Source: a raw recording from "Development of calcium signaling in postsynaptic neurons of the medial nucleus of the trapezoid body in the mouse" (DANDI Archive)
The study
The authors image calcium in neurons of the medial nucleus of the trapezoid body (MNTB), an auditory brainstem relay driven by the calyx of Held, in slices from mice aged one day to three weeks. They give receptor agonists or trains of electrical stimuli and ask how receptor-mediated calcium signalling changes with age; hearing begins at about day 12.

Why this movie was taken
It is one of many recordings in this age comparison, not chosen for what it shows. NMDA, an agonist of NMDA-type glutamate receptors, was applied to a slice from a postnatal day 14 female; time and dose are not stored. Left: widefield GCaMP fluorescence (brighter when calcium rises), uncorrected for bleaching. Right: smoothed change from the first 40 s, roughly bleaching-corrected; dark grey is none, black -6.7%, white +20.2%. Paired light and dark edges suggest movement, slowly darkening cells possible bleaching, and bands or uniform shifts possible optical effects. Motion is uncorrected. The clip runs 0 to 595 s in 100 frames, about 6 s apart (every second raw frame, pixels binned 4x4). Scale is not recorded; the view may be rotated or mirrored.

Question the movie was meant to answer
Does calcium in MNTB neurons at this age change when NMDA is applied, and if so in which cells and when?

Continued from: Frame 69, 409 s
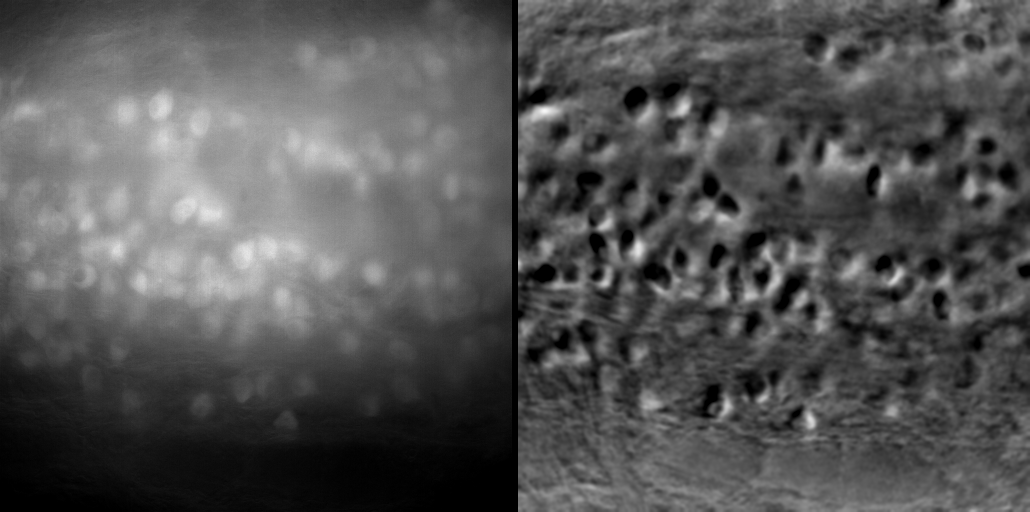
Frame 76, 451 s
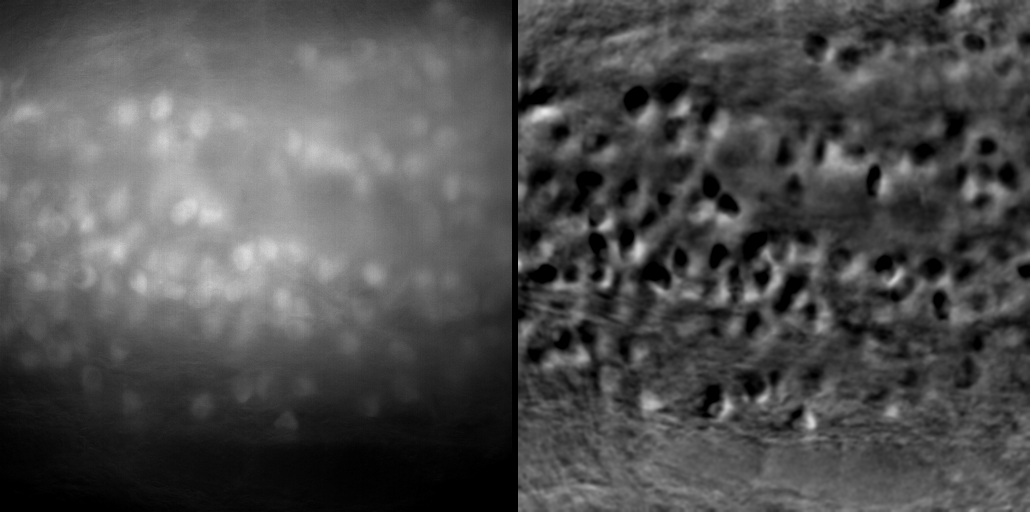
The principal neurons are still losing signal without any new recruitment. The clearest change is in the late riser of the pair of large somata: its remaining bright flank shrinks step by step from 409 s, and by 451 s most of the cell is dark. This fits calcium clearance finally catching up with entry in one of the last responders. In the sparse group, the blurred cell and the one farther along stay faintly raised, so recovery remains uneven.

Sideways drift alone would tend to strengthen bright and dark edges together. Here dark interiors deepen while several bright flanks weaken, including the flank of the late riser's neighbour, which never filled. That points to shared focus loss or bleaching of bright somata beyond the rough correction, alongside any calcium fall. The late riser's larger change could be genuine recovery, but its darkness below baseline is not evidence of calcium below rest.

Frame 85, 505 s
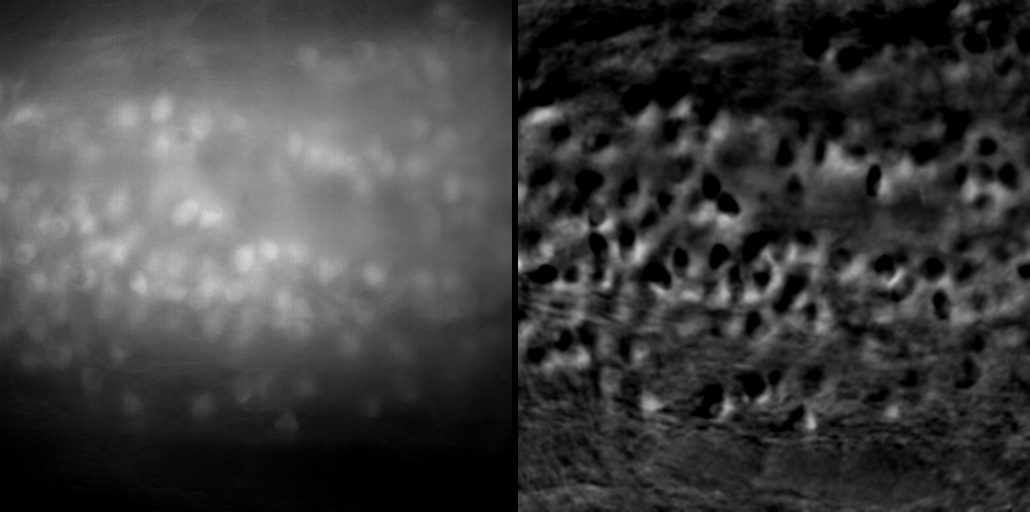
The principal neurons show no new calcium response between 451 and 505 s, and there is little further recovery that can be trusted. Through 493 s, the bright flanks and dark interiors across the dense cluster keep nearly the same pattern. In the sparse group, the blurred cell and the one farther along stay lighter than their surroundings. A signal this persistent could be residual NMDA-driven entry balanced by clearance, but a lasting shift in position or focus would look much the same.

Between 493 and 505 s, tissue on both sides of the nucleus darkens abruptly, including cell-free tissue, while the central somata barely change. Calcium clearance should follow cells, whereas this dimming follows the edges of the view, in bright and dim tissue alike, so it is probably an illumination or camera effect. Darker somata near those margins, including the pair of large somata, therefore should not be counted as recovering at this step.

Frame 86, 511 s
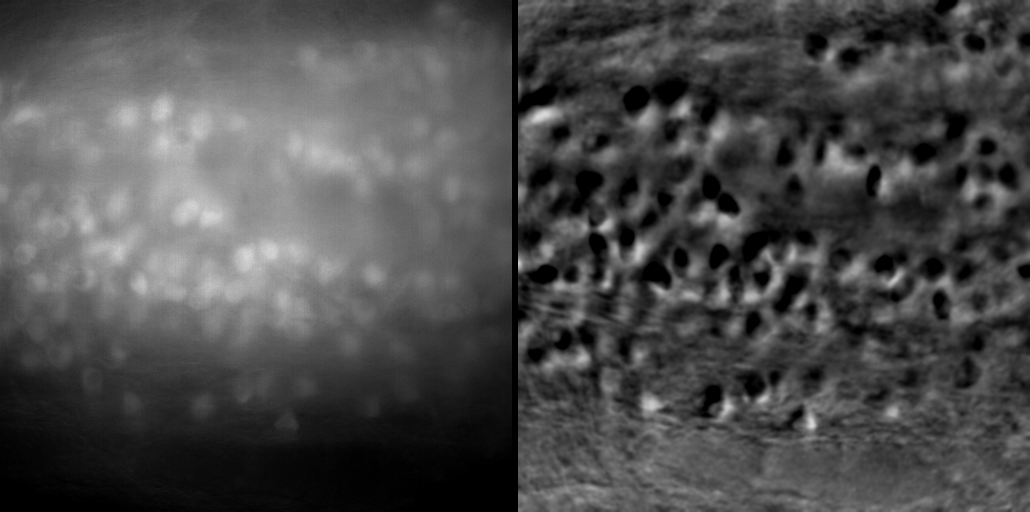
The principal neurons show no new calcium response between 505 and 511 s: the somata of the dense cluster keep the same dark interiors and bright flanks, and no cell fills. The tissue on both sides of the nucleus, which darkened by 505 s, lightens again within this one step, and cell-free tissue does so as strongly as anywhere. Calcium in neurons or neuropil would not return in step with tissue that has no visible cells, so this supports the optical explanation for the earlier dip.

With that background restored, the pair of large somata are again distinct dark cells, so their fading before 505 s was not created by the dip, although focus and bleaching still limit how much of it is calcium clearance. In the sparse group, the blurred cell and the one farther along remain lighter than their surroundings. They look slightly brighter now, but so does the tissue around them, so this is not evidence of renewed NMDA-driven entry.

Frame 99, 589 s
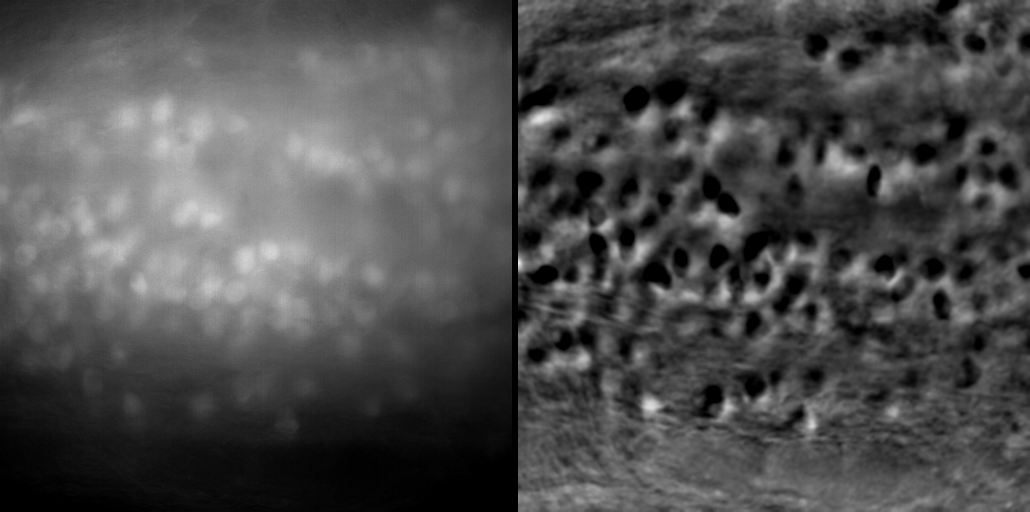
The principal neurons stay in their late, quiet state from 511 to 589 s: no soma fills, the brightness of the nucleus is level, and no further fall can confidently be called calcium clearance. The pair of large somata remain dark. An elongated dark patch in the dense cluster lightens slightly, but it stays near or below baseline while neighbouring edges keep their pattern, so a small focus change or imperfect bleaching correction explains it better than new calcium entry. Somata go on losing contrast, which with a level background points to focus rather than calcium. The margins dim around 523 s and recover by 535 s, including cell-free tissue, repeating the optical dip seen earlier.

In the sparse group, the blurred cell and the one farther along remain lighter. Lingering NMDA-driven entry is possible, but a lasting displacement is equally plausible.

Over the whole movie, the best evidence for an NMDA response is the rise that began about 162 s, spread to about seven in ten somata by 198 s and lifted the whole cell band by 5 to 6% before fading over some two to three minutes. The minority of neurons that never clearly responded may have less NMDA-receptor drive, poorer drug access or stronger magnesium block, or may have been hidden by movement.

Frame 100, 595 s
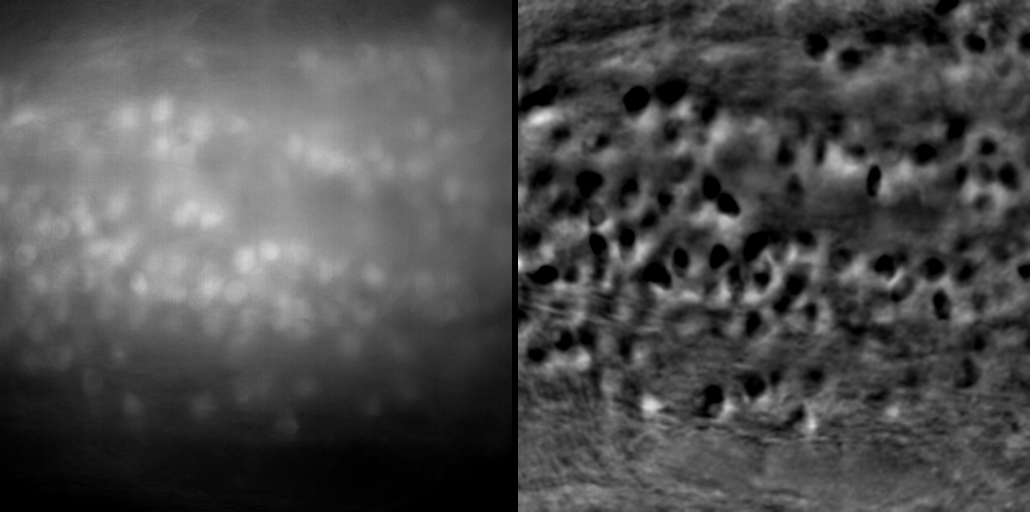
The principal neurons do not visibly change between 589 and 595 s. Somata in the dense cluster keep the same dark interiors and bright rims, and no cell fills or fades by more than frame-to-frame flicker. The recording therefore ends without a second calcium rise.

The compact bright spots beyond the main band also persist. One lies beside a dark partner, as expected for a displaced cell, while another looks more evenly filled and could still hold raised calcium. Continued NMDA-driven entry balanced by clearance is possible there, but six minutes or more after the first rises, accumulated drift is at least as plausible.

The cell band ends slightly dimmer than it was before the response, by about as much as continued bleaching could explain, so the nucleus as a whole has probably returned near rest. Single somata cannot be judged, because movement and focus now dominate their pattern. The case for a calcium response rests on the rise that began about 162 s and spread across most of the nucleus. Linking it to NMDA remains an inference without the application time.

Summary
MNTB principal neurons relay calyx of Held input as inhibition. Added NMDA should raise their calcium through NMDA receptors, where depolarization relieves magnesium block, and through voltage-gated channels, until pumps, exchangers and buffers restore it. The neurons were quiet to 156 s while the slice crept slowly sideways. Calcium then rose across the nucleus: the first somata brightened at 162 s, about a fifth stood out by 168 s and about seven in ten by 198 s, when very few stood out less than before. The whole cell band, somata and the tissue between them, climbed 5 to 6% and stayed there from about 222 to 264 s, while a few single cells filled late (228 to 264 s). It then fell slowly, fastest near 390 s, and was back at its earlier brightness by about 409 s, with no second rise by 595 s.

The tissue also moved by about half a soma width and lost focus, so responses in single cells, and especially their recovery, are uncertain. But fine detail was not improving enough to explain the gain in soma contrast, sideways movement should not brighten most somata together, and the lift followed the nucleus rather than the cell-free tissue.

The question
The movie gives a fairly clear answer to whether and when calcium changed, and a weaker one to why. Calcium rose in most principal neurons, starting about 162 s, peaking in soma contrast near 198 s and in the whole band at about 220 to 265 s, and mostly recovering by about 410 s. The rise was small, a few per cent, and uneven. A second recording from this animal and two from other day 14 animals show a similar hump beginning at roughly 150 to 190 s, while one day 21 recording with even more drift shows none, so movement alone is a poor explanation. The shared timing fits a drug reaching the slice, but without application time, dose, vehicle or blocker the rise cannot be firmly assigned to NMDA. One day 7 recording rose by about 17%; with one recording each, differing doses or signal quality could account for that, so these comparisons do not establish an age effect.

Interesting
1. Somata peaked before the tissue around them: their contrast was falling by 222 s while the band was still brightening. Deeper cells or dendrites may fill later as NMDA penetrates, or the somata may simply have drifted out of focus. Confidence is low to moderate. Test with motion-corrected volumetric imaging and a fast local NMDA puff.

2. Tissue movement quickened about fivefold as calcium rose and peaked near 198 s. NMDA-receptor activation swells neurons in culture (PMC9558009), so swelling could contribute, but drift began earlier and a solution change could also disturb the slice. Confidence that movement changed is high, that swelling caused it is low. Test with vehicle controls and a calcium-insensitive volume marker.

3. Neurons differed: some brightened early, a few filled a minute or more later beside cells that were already fading, and a minority never clearly responded. Accounts of NMDA receptors at this age range from reduced (PMC6961283) to maintained and faster (cited in PMC3289649), so uneven receptor content is plausible, as are drug access and magnesium block. Confidence is moderate that timing differed, low for the cause. Test with magnesium-free solution, an NMDA-receptor blocker and a final high-potassium challenge.

